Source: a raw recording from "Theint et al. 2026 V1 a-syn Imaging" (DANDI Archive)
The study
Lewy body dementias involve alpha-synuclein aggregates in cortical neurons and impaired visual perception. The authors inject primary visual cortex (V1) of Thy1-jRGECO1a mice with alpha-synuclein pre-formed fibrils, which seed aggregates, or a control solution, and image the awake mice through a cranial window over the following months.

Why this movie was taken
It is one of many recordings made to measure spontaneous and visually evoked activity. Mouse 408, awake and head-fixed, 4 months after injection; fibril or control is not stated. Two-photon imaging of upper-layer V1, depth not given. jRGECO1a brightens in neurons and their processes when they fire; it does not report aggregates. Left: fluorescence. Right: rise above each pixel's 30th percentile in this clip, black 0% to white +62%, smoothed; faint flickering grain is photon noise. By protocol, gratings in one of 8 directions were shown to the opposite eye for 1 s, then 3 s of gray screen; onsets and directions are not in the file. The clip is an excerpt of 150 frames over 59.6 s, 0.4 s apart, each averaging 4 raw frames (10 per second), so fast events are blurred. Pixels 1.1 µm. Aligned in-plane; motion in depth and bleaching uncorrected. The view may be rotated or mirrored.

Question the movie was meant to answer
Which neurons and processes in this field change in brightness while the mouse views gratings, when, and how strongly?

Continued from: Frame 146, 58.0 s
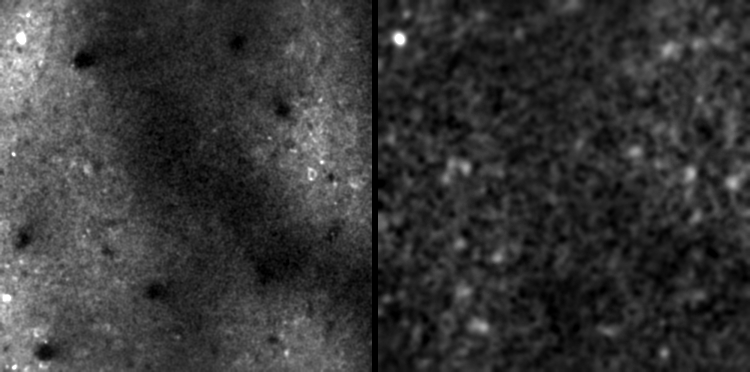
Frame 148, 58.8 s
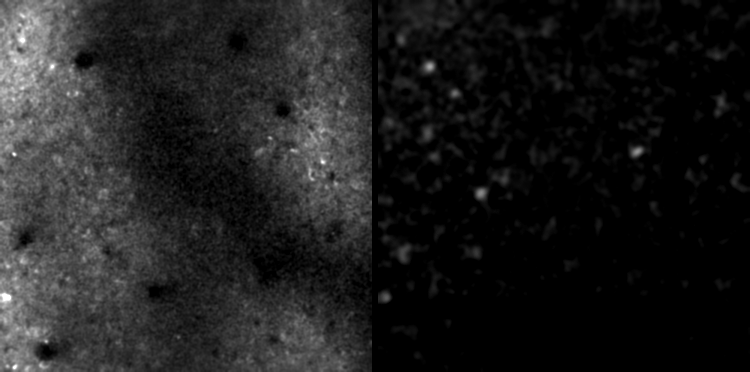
A neuron at the shadow margin, on the side of the ring-shaped cluster, fires a strong burst as the widespread lift ends. It climbs from modest at 58.0 s to the top of the scale at 58.4 s while the neuropil around it falls, and it remains the clearest site on that side at 58.8 s. It behaved similarly at 14.4, 26.4 and 46.4 s, late in those lifts, so it is probably a late visual responder. The corner neuron and a cluster soma also stay bright at 58.4 s, so their firing outlasts the shared neuropil signal.

The neuropil falls from about 10% to 3% above baseline at 58.4 s and to about 3% below it at 58.8 s, and the corner and cluster cells fade with it. The image slides by only about 0.7 µm in-plane between these last frames, much less than a soma, and its fine structure is otherwise preserved. Calcium clearance after the response is the simpler reading. Two sites newly raised across the shadow, on the corner cell's side, are probably starting to fire, although they are weak.

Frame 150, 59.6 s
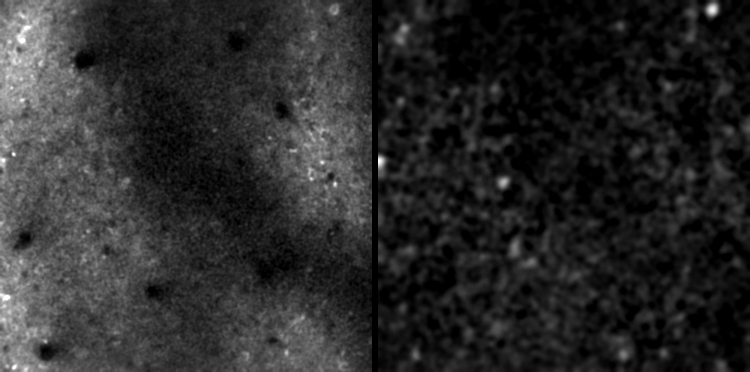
A neuron across the vessel shadow from the ring-shaped cluster fires while the shared signal is low. It is faint at 58.8 s and rises to nearly 40% at 59.2 s, when almost everything else lies below baseline, and it holds that level at 59.6 s. A close neighbour, weakly raised at 58.8 s, is lost as this cell climbs, so the two probably fire separately. The shadow-margin neuron of the last note is also gone by 59.2 s, as rapid calcium clearance would predict.

By 59.6 s the neuropil has gone from about 5% below to 4% above baseline in one step, a weak, grainy recovery like those after earlier dips. An edge cell on the burst neuron's side, already modest at 59.2 s, is now near the top of the scale, which supports spiking. A ring-shaped soma in a corner on the cluster side also brightens strongly, as it had at 28.4 and 52.0 s. These bursts fall between lifts, so they are probably spontaneous or late activity rather than the main response to a grating.

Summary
Excitatory V1 neurons raise their calcium when they spike, and jRGECO1a reports this in somata and neuropil. Here sparse firing passes from cell to cell, mostly in bursts lasting from under a second to about two seconds. Clear examples are cluster somata at 25.2–25.6, 28.4, 44.8–45.2 and 57.2–57.6 s, and a neuron just beyond the cluster at 6.4, 14.4, 18.4, 26.4 and 30.0–30.4 s.

Over this runs a shared rhythm with a 4.0 s period, the length of the stimulus cycle. The neuropil lifts for about 0.8 s, most strongly at 2.0, 14.0, 26.0, 34.0, 46.0 and 58.0 s (8–14%) and more weakly between. It then falls in every cycle, often to 3–9% below baseline. Vessel lumens brighten much less than the tissue beside them, which argues against stray screen light. Fine structure is preserved in the falls, which argues against depth shifts. They may reflect reduced activity after the stimulus, or blood absorption. Activity shows no clear lasting trend.

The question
The movie answers this largely. Field brightness is timed to the 4.0 s cycle (47% of its variance, against at most 16% expected by chance), and so are 38 of 98 active soma-sized sites, where about one is expected by chance. Some fire with the lift: the neuron beyond the cluster, a corner neuron, and the shadow-margin soma. Others fire between lifts, as does the cluster soma at 44.8 s. A visual response is therefore likely, although onsets are not recorded and stimulus-linked arousal could contribute. Direction tuning cannot be tested. The strongest somata reach the display ceiling, at least 62% above baseline; 0.4 s averaging blurs timing, and individual processes cannot be followed. One clip of unstated treatment says nothing about fibrils.

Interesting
1. On average the lift is about 10% at one end of the field and near zero at the other, where the later fall is deepest. Retinotopy could explain this, with excitation where the stimulus is mapped and suppression beside it. The gradient is clear, its cause a guess. Retinotopic mapping and calcium-insensitive fluorescence would test it, since gratings also lower GFP brightness through blood absorption (PMC12119086).

2. Neighbours can prefer opposite parts of the cycle: two far-edge somata about 25 µm apart fire at 34.8 s, with the lift, and at 36.0–37.6 s, after it. Tuning in mouse V1 is diverse, with only weak clustering (PMC4974656), so differing preferences or suppression by the stimulus could explain it. The timing is secure; the cause is not. Repeats sorted by direction would test it.

3. A tiny point near one edge stays bright throughout with almost no change. It could be lysosomal indicator, known in these mice (PMC6181368), or lipofuscin. Its persistence is clear, its identity a guess. Spectral imaging and lysosomal staining would help; it is not evidence of an aggregate.

